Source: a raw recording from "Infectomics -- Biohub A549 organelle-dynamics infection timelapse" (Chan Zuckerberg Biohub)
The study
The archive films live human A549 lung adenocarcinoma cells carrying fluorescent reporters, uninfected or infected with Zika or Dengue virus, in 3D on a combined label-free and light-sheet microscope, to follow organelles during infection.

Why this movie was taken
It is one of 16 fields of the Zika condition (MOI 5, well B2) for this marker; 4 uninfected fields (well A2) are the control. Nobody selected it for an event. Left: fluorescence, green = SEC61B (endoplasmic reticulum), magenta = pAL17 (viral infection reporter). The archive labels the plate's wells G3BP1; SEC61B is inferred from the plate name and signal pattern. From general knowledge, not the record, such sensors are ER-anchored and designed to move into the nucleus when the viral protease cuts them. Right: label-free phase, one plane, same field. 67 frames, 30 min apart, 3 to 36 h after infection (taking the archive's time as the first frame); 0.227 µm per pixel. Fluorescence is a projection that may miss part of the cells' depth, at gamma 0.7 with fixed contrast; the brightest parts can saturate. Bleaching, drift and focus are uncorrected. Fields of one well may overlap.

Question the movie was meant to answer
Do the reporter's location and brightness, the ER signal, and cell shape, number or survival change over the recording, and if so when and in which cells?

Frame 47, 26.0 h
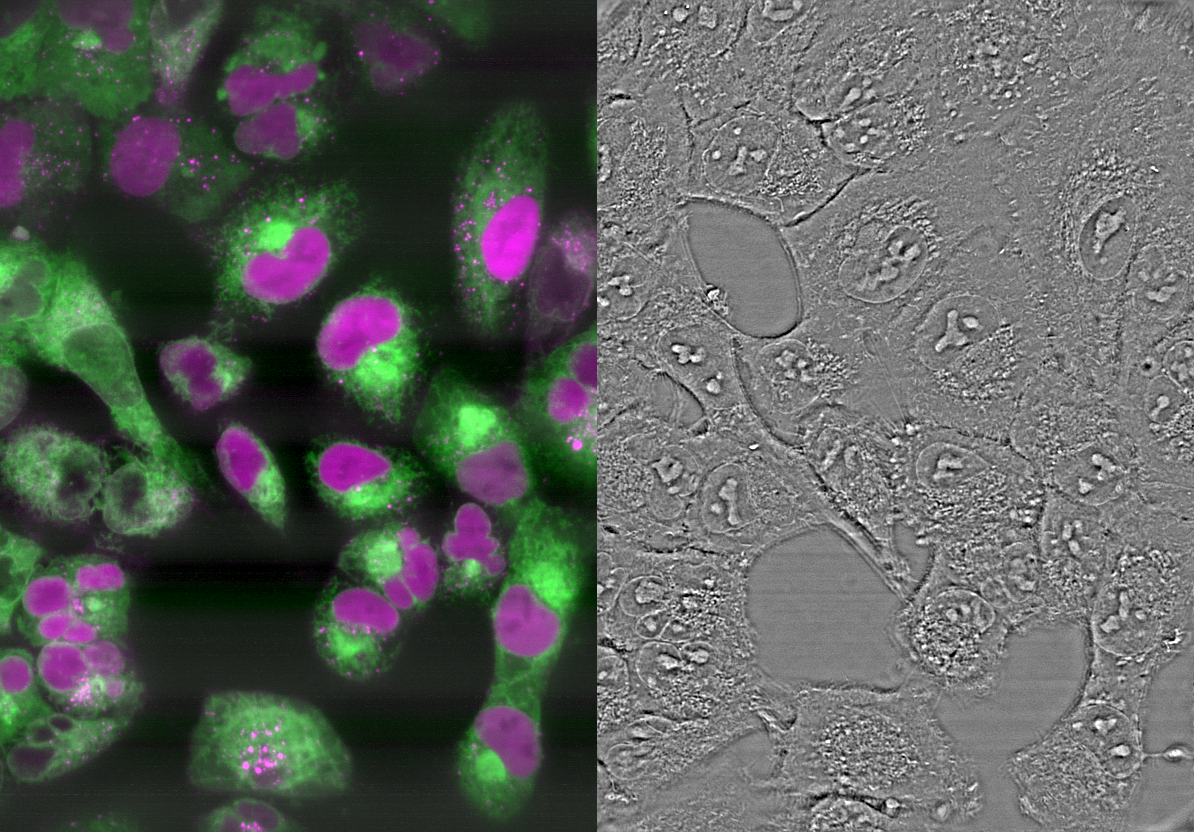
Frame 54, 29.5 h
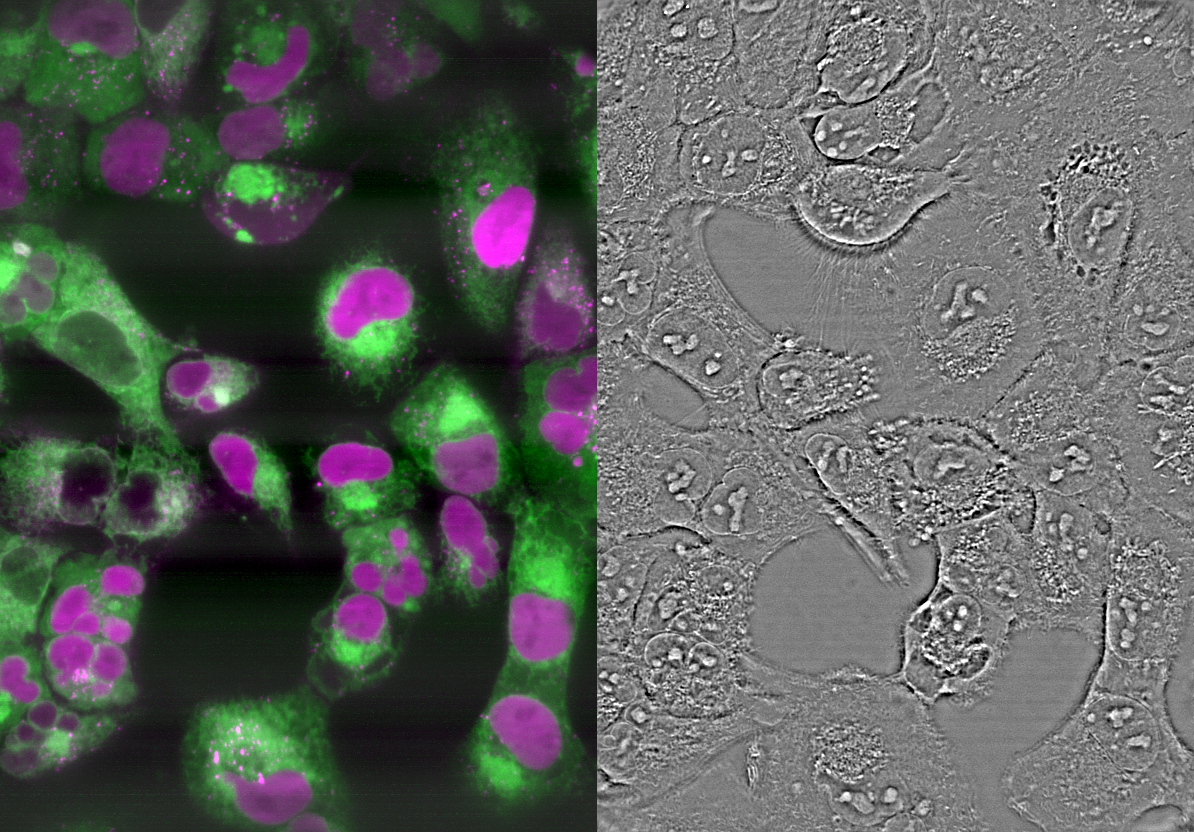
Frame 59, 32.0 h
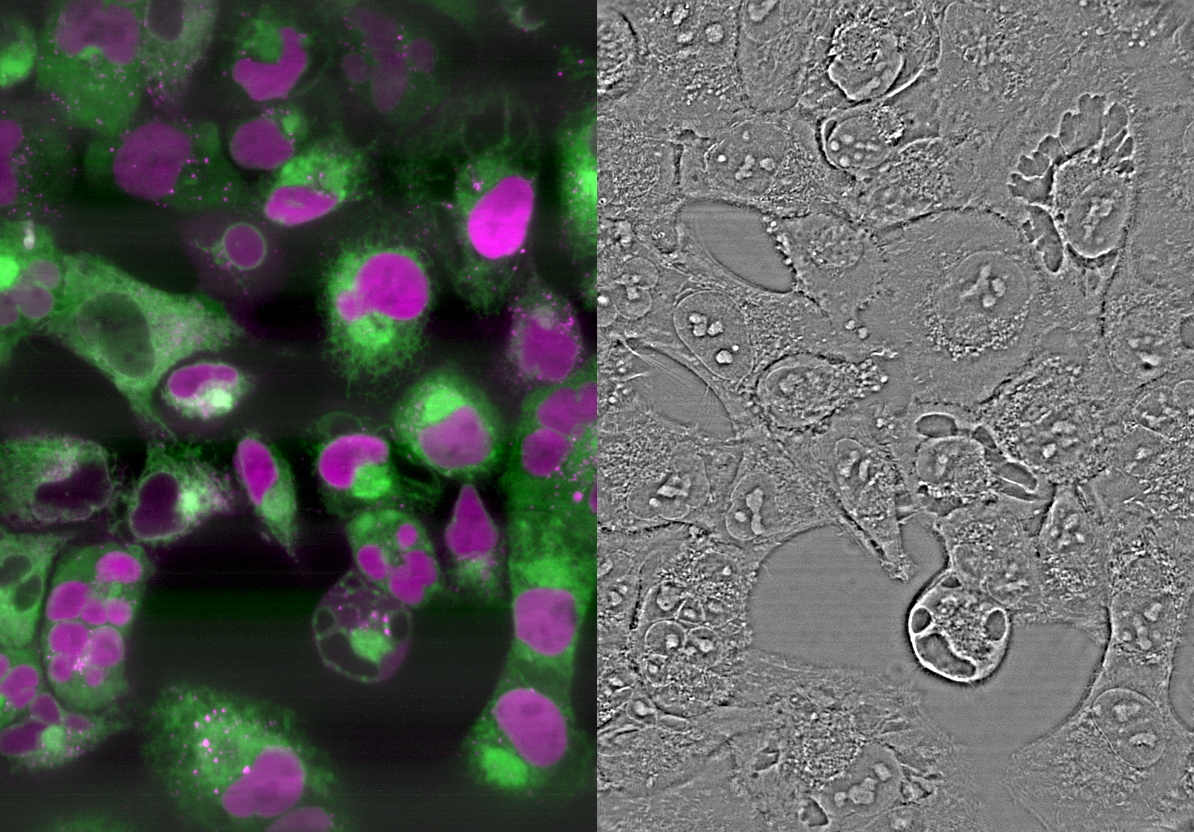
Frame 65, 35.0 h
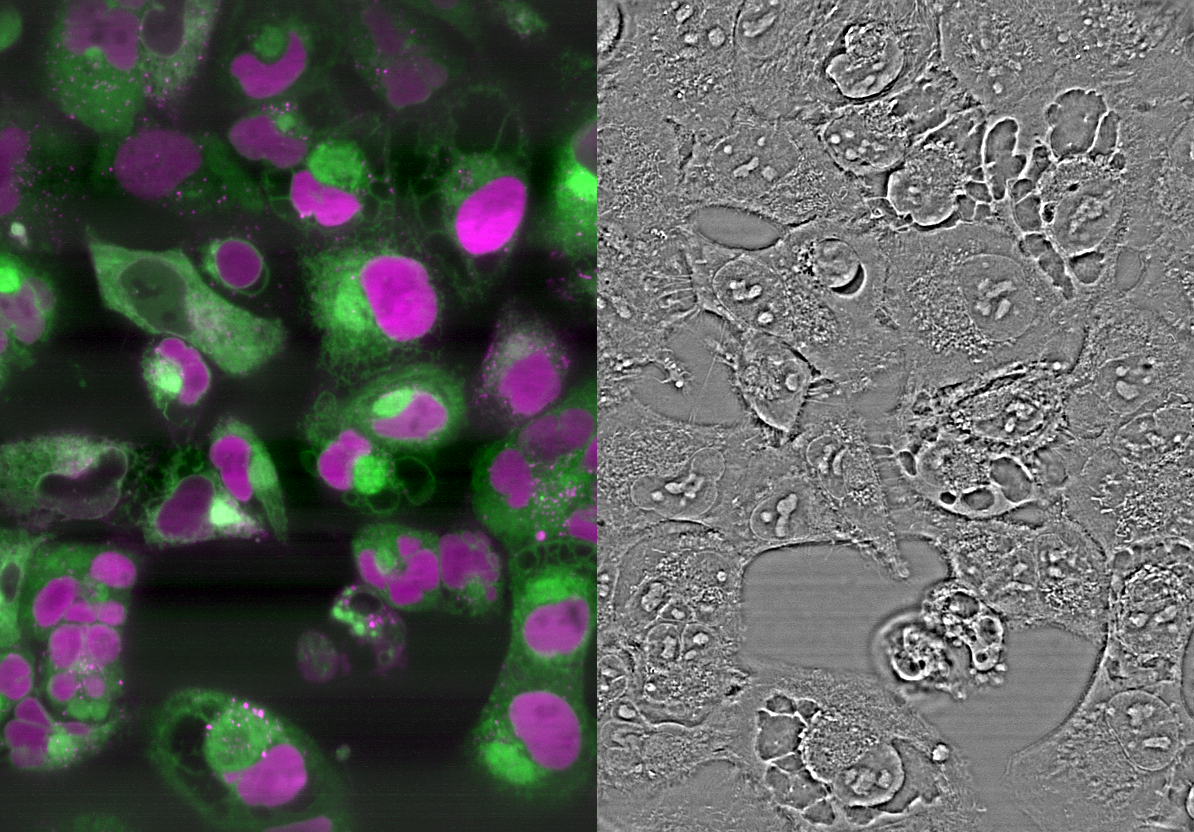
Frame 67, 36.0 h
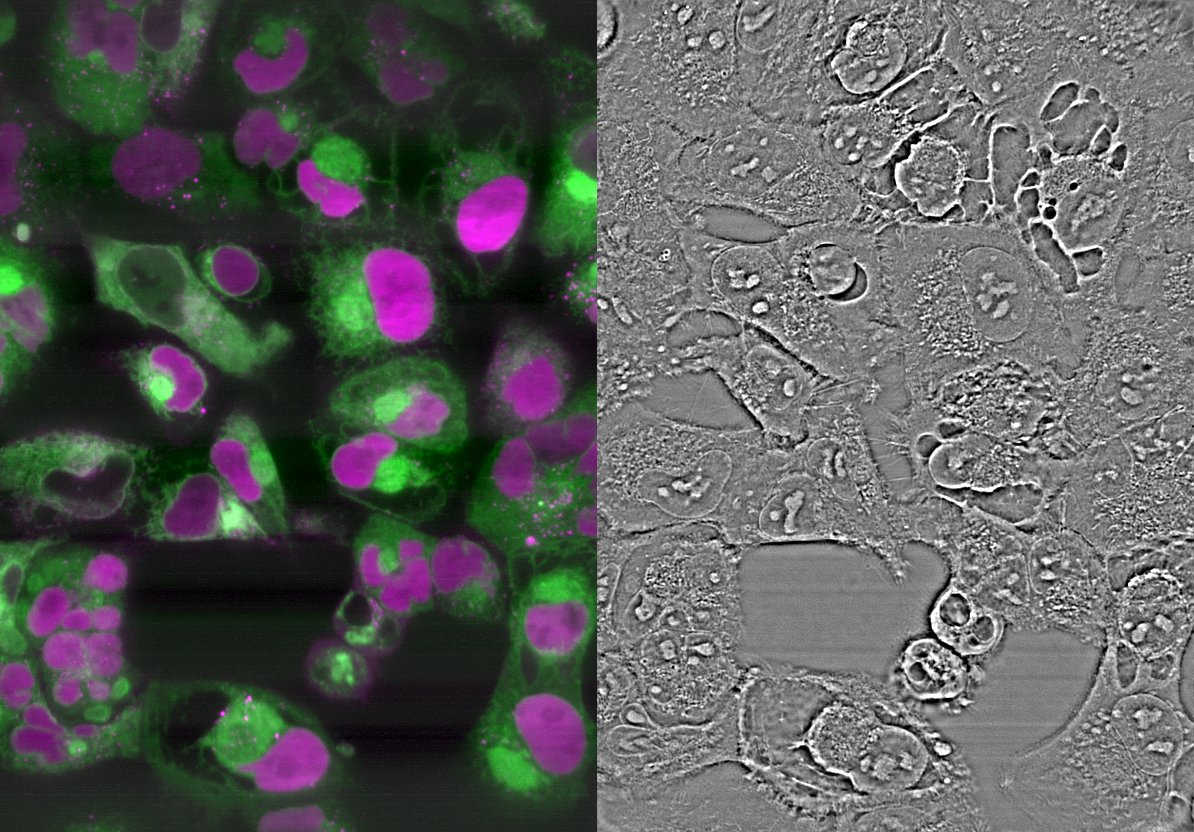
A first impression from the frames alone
A daughter born almost without ER mass builds a small, smooth, round nucleus that does not visibly grow or lobe. Seen: after separation at 31 h this daughter is a flat body with diffuse pAL17 and very little SEC61B signal. By 32 h it has a small, round, rimmed nucleus, and it keeps that form to 36 h. Its sister, which took the SEC61B mass, has a larger nucleus indented against the mass. Known: nuclear growth after mitosis draws on ER membrane and imported protein. Inference: one mitosis has made a natural comparison of sister cells with and without remodelled ER. Membrane supply may limit nuclear size, and the ER mass may be needed for indentation. Alternatives are unequal chromosome segregation, unequal cytoplasm volume, or ER outside the captured depth. A small daughter with little replication membrane could also show whether infection can be diluted by division.

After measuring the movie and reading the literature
Membrane-poor daughter cell keeps an ordinary-sized nucleus
In one dividing cell from a Zika-exposed culture, one daughter received only about a sixth to a quarter of the labelled internal membrane and kept a smooth, barely growing nucleus, but its outline was within the range of four other new nuclei, ended level with its sister's, and later gained a crescent-shaped blister on one side.

First, what could not be tested: nuclear volume, DNA content, the membrane layers of the crescent and infection of these individual cells. All sizes are projected outlines, and the central event is one cell.

At about 30.5 h a cell in the Zika-exposed well, carrying a compact SEC61B mass, divides and the mass goes whole to one daughter. The other is a flat body full of diffuse pAL17 with little SEC61B: 0.15-0.18 of the pair's signal with local background, 0.22-0.28 with a lower one. Two other mass-bearing divisions in the movie also split unequally (0.24, 0.29), so 3 of 3; two without a mass split evenly (0.50, 0.54). Body size accounts for part of this, and whether infection causes it is untested.

The poor daughter's nucleus is round and rimmed, grows only from 92 to 101 µm2 in four hours and does not lobe. That part of the first report holds. The contrast with its sister does not last: the sister reaches 123 µm2 and falls to 94 µm2 as its cell rounds up. Projection could create that fall, so equal volume is not shown. Four reference daughters span 69-112 µm2, so the nucleus is ordinary in absolute size. Against this, it is the smallest of six relative to its mother (0.41). The two other ER-poor daughters have nuclei near their sisters' size. Membrane supply as the limit is therefore not supported, nor excluded for the most extreme splits.

The reporter gives no clear support to dilution. It is flat in this nucleus while a neighbour rises, but across three pairs it is flat in two ER-poor daughters and rises in one, and the ER-rich sisters do not rise over the same window.

The first reader missed a later change. From 33.5 h the SEC61B rim splits on one side and a phase-dark, reporter-poor crescent opens, up to about 3 µm wide. It appears in both the fluorescence projection and the single phase plane, so projection alone is an unlikely cause, but a projection cannot tell a lifted outer membrane from a swollen cistern lying against the nucleus. At least two neighbours raise SEC61B-lined vacuoles in the same hours; none was noticed in a coarse look at two frames of one uninfected movie. It was seen in 1 of 3 ER-poor daughters.

The record reports none of this. The nearest opened paper is PMC8491657, where unequal ER reservoirs give unequal sibling nuclei in flies; outer-membrane swelling (PMC10264389) and Zika vacuolation (PMC7508361) are also known. What is left is a new instance, not a mechanism.

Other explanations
1. ER membrane supply limits nuclear size (first reader): about 20%. For: almost no growth, smallest relative to mother, fly precedent. Against: ordinary absolute outline, sister level by 36 h, 2 of 2 other ER-poor daughters not much smaller. Window only 5 h.
2. Unequal chromosomes or cytoplasm: about 20% as contributor. No DNA label. Diffuse pAL17 was shared 48:52 at frame 57, against very unequal cytoplasm, but 27:73 at frame 59 with a tighter outline and after nuclear import. Mottled chromatin without clear discrete nucleoli leaves an abnormal nucleus possible.
3. ER outside the captured depth: under 10% as the full account. Rim, juxtanuclear ER and puncta are sharp at frames 59-67; a thin flat periphery could be missed.
4. ER mass causes indentation: plausible (about 60%), the mass sits in the concavity in several cells. But the two other ER-poor daughters, which kept a smaller mass, also lobed or bulged in part; no perturbation.
5. Crescent is an endosome, phagosome or outside gap: about 20%. Against: SEC61B on its outer border, tips joining the nuclear rim, origin as a split rim. A debris-filled vacuole in field_B_2_001002 looks different.
6. Division dilutes infection: cannot tell. Summed pAL17 from +2.5 to +5 h in ER-poor daughters: flat in 2 of 3 (434 to 458; 557 to 568), rising in 1 of 3 (1050 to 1476). ER-rich sisters did not rise in that window either (1343 to 986; 732 to 663; 1223 to 1178). So inherited ER does not predict reporter rise; losing an ER-anchored substrate would also flatten it.

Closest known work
Nearest opened: PMC8491657 (passages). Drosophila neuroblasts; an unequal ER/nuclear-membrane reservoir, cut off by the furrow, gives sibling nuclei differing >30-fold in volume despite equal DNA. Same: unequal ER at division. Differs: programmed asymmetric division with a real size difference; here outlines end level, in human cells of a Zika-exposed well. Left as new: a compact ER mass going to one daughter in 3 divisions of one movie, and one crescent at an ER-poor nucleus.
PMC10264389 (opened, passages): ER stress in mouse fibroblasts disassembles LINC complexes; outer nuclear membrane swelling. Same kind as the crescent if that is an envelope blister; differs in cause and scale, no virus.
PMC7508361 (opened, passages): Zika-infected human myoblasts; paraptosis-like vacuolation, nuclear alterations, less dense ER lumen. Passages read report no envelope blister or division.
PMC5470047 (Monel 2017, tried, not in the open collection; known from its citation in PMC7508361): Zika-induced vacuolation.
Abstracts only: PMC4554919, PMC13337110 (ER partitioning); PMC6478680 (Lem2 and nuclear size in fission yeast).

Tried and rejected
A low-threshold segmentation gave mother 355 µm2 and sister 192 to 122 µm2, the sister larger throughout; it took in cytoplasm and used one global cut for nuclei of different brightness, so per-nucleus thresholds replaced it. Frames 57-58 were rejected because the mask captured the whole reporter-filled body. The frame-60 ER outline included a bright neighbour. My earlier statement that the reporter separates ER-poor from ER-rich sisters was withdrawn: the other two divisions do not follow it. The uninfected division at frames 38-43 left the crop; the pale reporter-negative division in field_B_2_002001 was not quantified. Nuclear volume cannot be measured from projections.

